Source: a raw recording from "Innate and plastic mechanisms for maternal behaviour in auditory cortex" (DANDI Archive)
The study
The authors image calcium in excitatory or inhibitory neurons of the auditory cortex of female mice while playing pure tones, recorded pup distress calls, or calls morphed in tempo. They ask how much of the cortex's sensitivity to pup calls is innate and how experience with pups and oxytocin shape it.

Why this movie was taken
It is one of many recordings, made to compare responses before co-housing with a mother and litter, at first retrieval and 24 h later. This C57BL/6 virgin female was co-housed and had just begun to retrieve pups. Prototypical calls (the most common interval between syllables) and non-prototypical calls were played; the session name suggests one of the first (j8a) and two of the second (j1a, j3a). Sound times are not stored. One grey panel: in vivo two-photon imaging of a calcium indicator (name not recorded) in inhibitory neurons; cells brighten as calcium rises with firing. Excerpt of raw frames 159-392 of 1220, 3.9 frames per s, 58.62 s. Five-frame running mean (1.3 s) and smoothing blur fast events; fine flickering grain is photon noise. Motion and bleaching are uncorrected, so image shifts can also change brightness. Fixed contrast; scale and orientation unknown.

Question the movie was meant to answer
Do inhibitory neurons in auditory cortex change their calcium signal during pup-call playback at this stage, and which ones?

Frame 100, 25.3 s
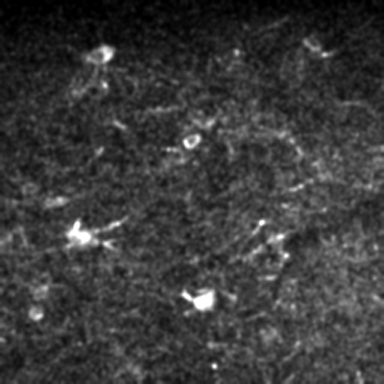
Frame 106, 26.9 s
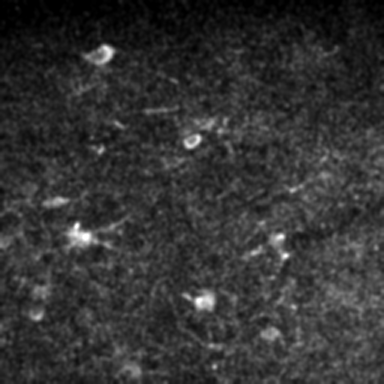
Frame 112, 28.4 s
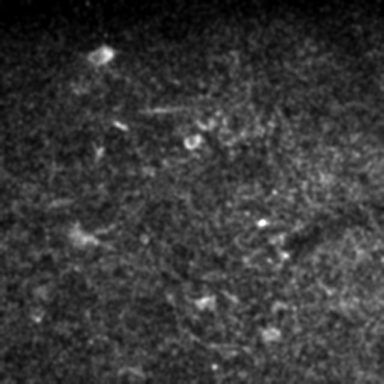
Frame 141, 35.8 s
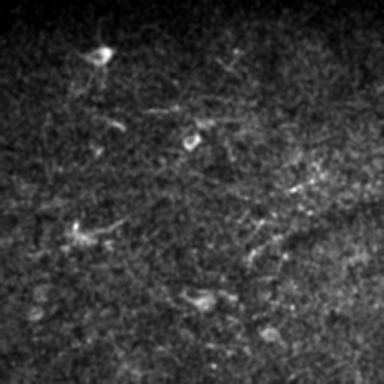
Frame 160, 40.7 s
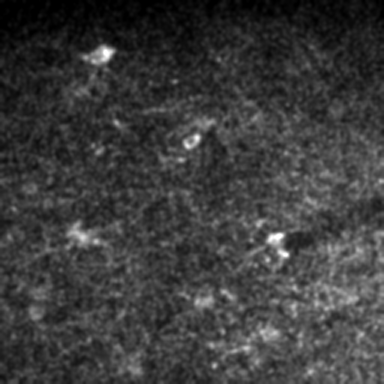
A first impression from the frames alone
Different inhibitory cells dominate on two visits to nearly the same depth. Seen: at 24.6-25.3 s the soma below the vessel and the multipolar neuron are intense and the vessel-end soma is moderate. At 46.8-48.4 s the vessel-end soma and its processes are intense and the other two are weaker, although many dendrites, beaded branches and the edge process at the bottom recur. Known: an axial shift can raise some cells and dim others, but only by changing which parts are cut. Inference: the exchange of dominance with similar outlines suggests calcium in separate inhibitory cells, perhaps for different sounds, call tempos or behavioural states. This is the strongest evidence in the excerpt for cell-specific activity.

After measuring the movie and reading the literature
Two inhibitory cells swap brightness at similar depth
When the brain drifted twice to nearly the same depth, one nerve cell looked about twice as bright the second time while another looked dimmer, probably because each cell's calcium varied on its own, although a small focus difference is not fully excluded.

Three tests that would settle this cannot be run: a calcium-insensitive channel, a depth stack, and alignment to sound or behaviour times. One calibration also came out against a simple reading. Even within a single visit, frames with similarly matched backgrounds can differ in the brightness of these cells by as much as the two visits do. The conclusion is therefore limited.

Inhibitory neurons are sparse in cortex, and a cell that brightens in an unregistered recording may have fired or merely moved into focus. This movie makes two similar tissue excursions about 22 s apart. With the somata masked, the background passes through similar textures both times and, near the centre of each excursion, agrees about as well as neighbouring frames of one visit do.

What is seen is clear. The soma at the end of the vessel goes from 426 to 768 units, the soma below the vessel from 878 to 601 and the multipolar cell from 796 to 559, while two other somata hold steady. Among 54 matched frame pairs the vessel-end soma is brighter and the lower soma dimmer in 50. That holds in 11 of 11 of the best-matched pairs, although the lower soma dims by 1.3-fold or more in only 3 of them. It also holds in 28 of 28 pairs in which a small focus-sensitive spot and both steady somata also agree. No moment of the first visit brings the vessel-end soma above 445, against 803 in the second. These pairs come from one pair of visits and are not independent.

The multipolar cell does not earn its place: it is dimmer in 38 of 54 pairs but in only 4 of the 11 best-matched. In the earlier part of the excursion the exchange appears in only 17 of 151 pairs, and two neurites around the vessel-end soma differ between visits. A small local change of cut remains the main rival.

The five-frame average is unlikely to create the exchange, because dwell is longer than the average (12 and 9 frames) and dilution would dim all cells of a visit. Clipping hides part of it. The excerpt, 234 of 1220 raw frames, contains only these two visits, so how typical they are is unknown.

I infer cell-specific calcium in two cells. Whether sound, call tempo, movement or arousal drove it is untested. Opposite changes occur in five of five other movies, but depth is poorly controlled there.

The source paper could not be opened. Heterogeneous activity of individual inhibitory cells in auditory cortex is already published (PMC10216262), as is the focus-shift confound (PMC7318612). This is probably real, and ordinary.

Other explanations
1. Small axial offset or local tilt. Predicts changed neurites near V, and brightness differences of this size within one visit: both are seen. Also predicts that the neighbouring spot, T and ring cell change and that some visit-1 frame reproduces V at about 800: neither is seen (703 vs 687; V max 445). About 20-25% for V, 30% for B, 55% for M.

2. Global brightness, laser change or bleaching. Predicts one direction for all. Against: V up, B down, controls flat. <2%.

3. Running average. A faster pass would dilute every cell in that visit; the dwell is 12 and 9 frames against a 5-frame average, and B is brighter in the visit where V is dimmer. <3%.

4. Display clipping or lateral misregistration. Clipping compresses the effect; lateral shifts agree to <0.4 px. <2%.

5. Movement or arousal drive with different gain per cell (a cause within the calcium reading). Both peaks fall in tissue excursions and all three cells peak together near mid-visit. Cannot be separated from sound drive; about 50% as the driver, inference.

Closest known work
Nearest: PMC10216262 (opened, passages). States that, without sound, somatostatin and other neurons in mouse auditory cortex have heterogeneous activity relations with arousal state. Same: individual inhibitory cells in auditory cortex differ in when they are active. Differs: motion-corrected, many sessions, running and pupil measured; no pup calls or maternal experience. Left as new: only this example with a depth comparison, no new principle.

PMC7318612 (opened, passages): axial shifts of several microns change intensity and distort behaviour correlations in VIP-interneuron synaptic imaging. Same confound; differs in using synapses, a reference volume and a second colour channel.

PMC4460767 (opened, passages): VIP cells in auditory cortex tend to be intensity-selective, unlike PV cells. Guided patch recordings under anaesthesia, tones.

PMC8387235 (opened, passages): pup-call responses in auditory cortex rise up to retrieval onset in co-housed virgins; units and photometry, no inhibitory-cell comparison.

PMC6751373 and PMC5030095: abstracts only, movement and interneurons.

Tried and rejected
- First registration failed on a library argument; replaced.
- First cross-movie detector missed the visible case in the main movie; its zeros are discarded, and the rerun recovers f98->186.
- Patch-shape correlation around V is uninformative (0.25-0.35): bright pixels are clipped and neurites differ.
- Treating background similarity >=0.2 as sufficient proof of equal depth was rejected after the within-visit calibration.
- Including M in the exchange was rejected: all three cells change by >=1.3x in 12 of 54 matched pairs and 0 of 11 at the strictest match.

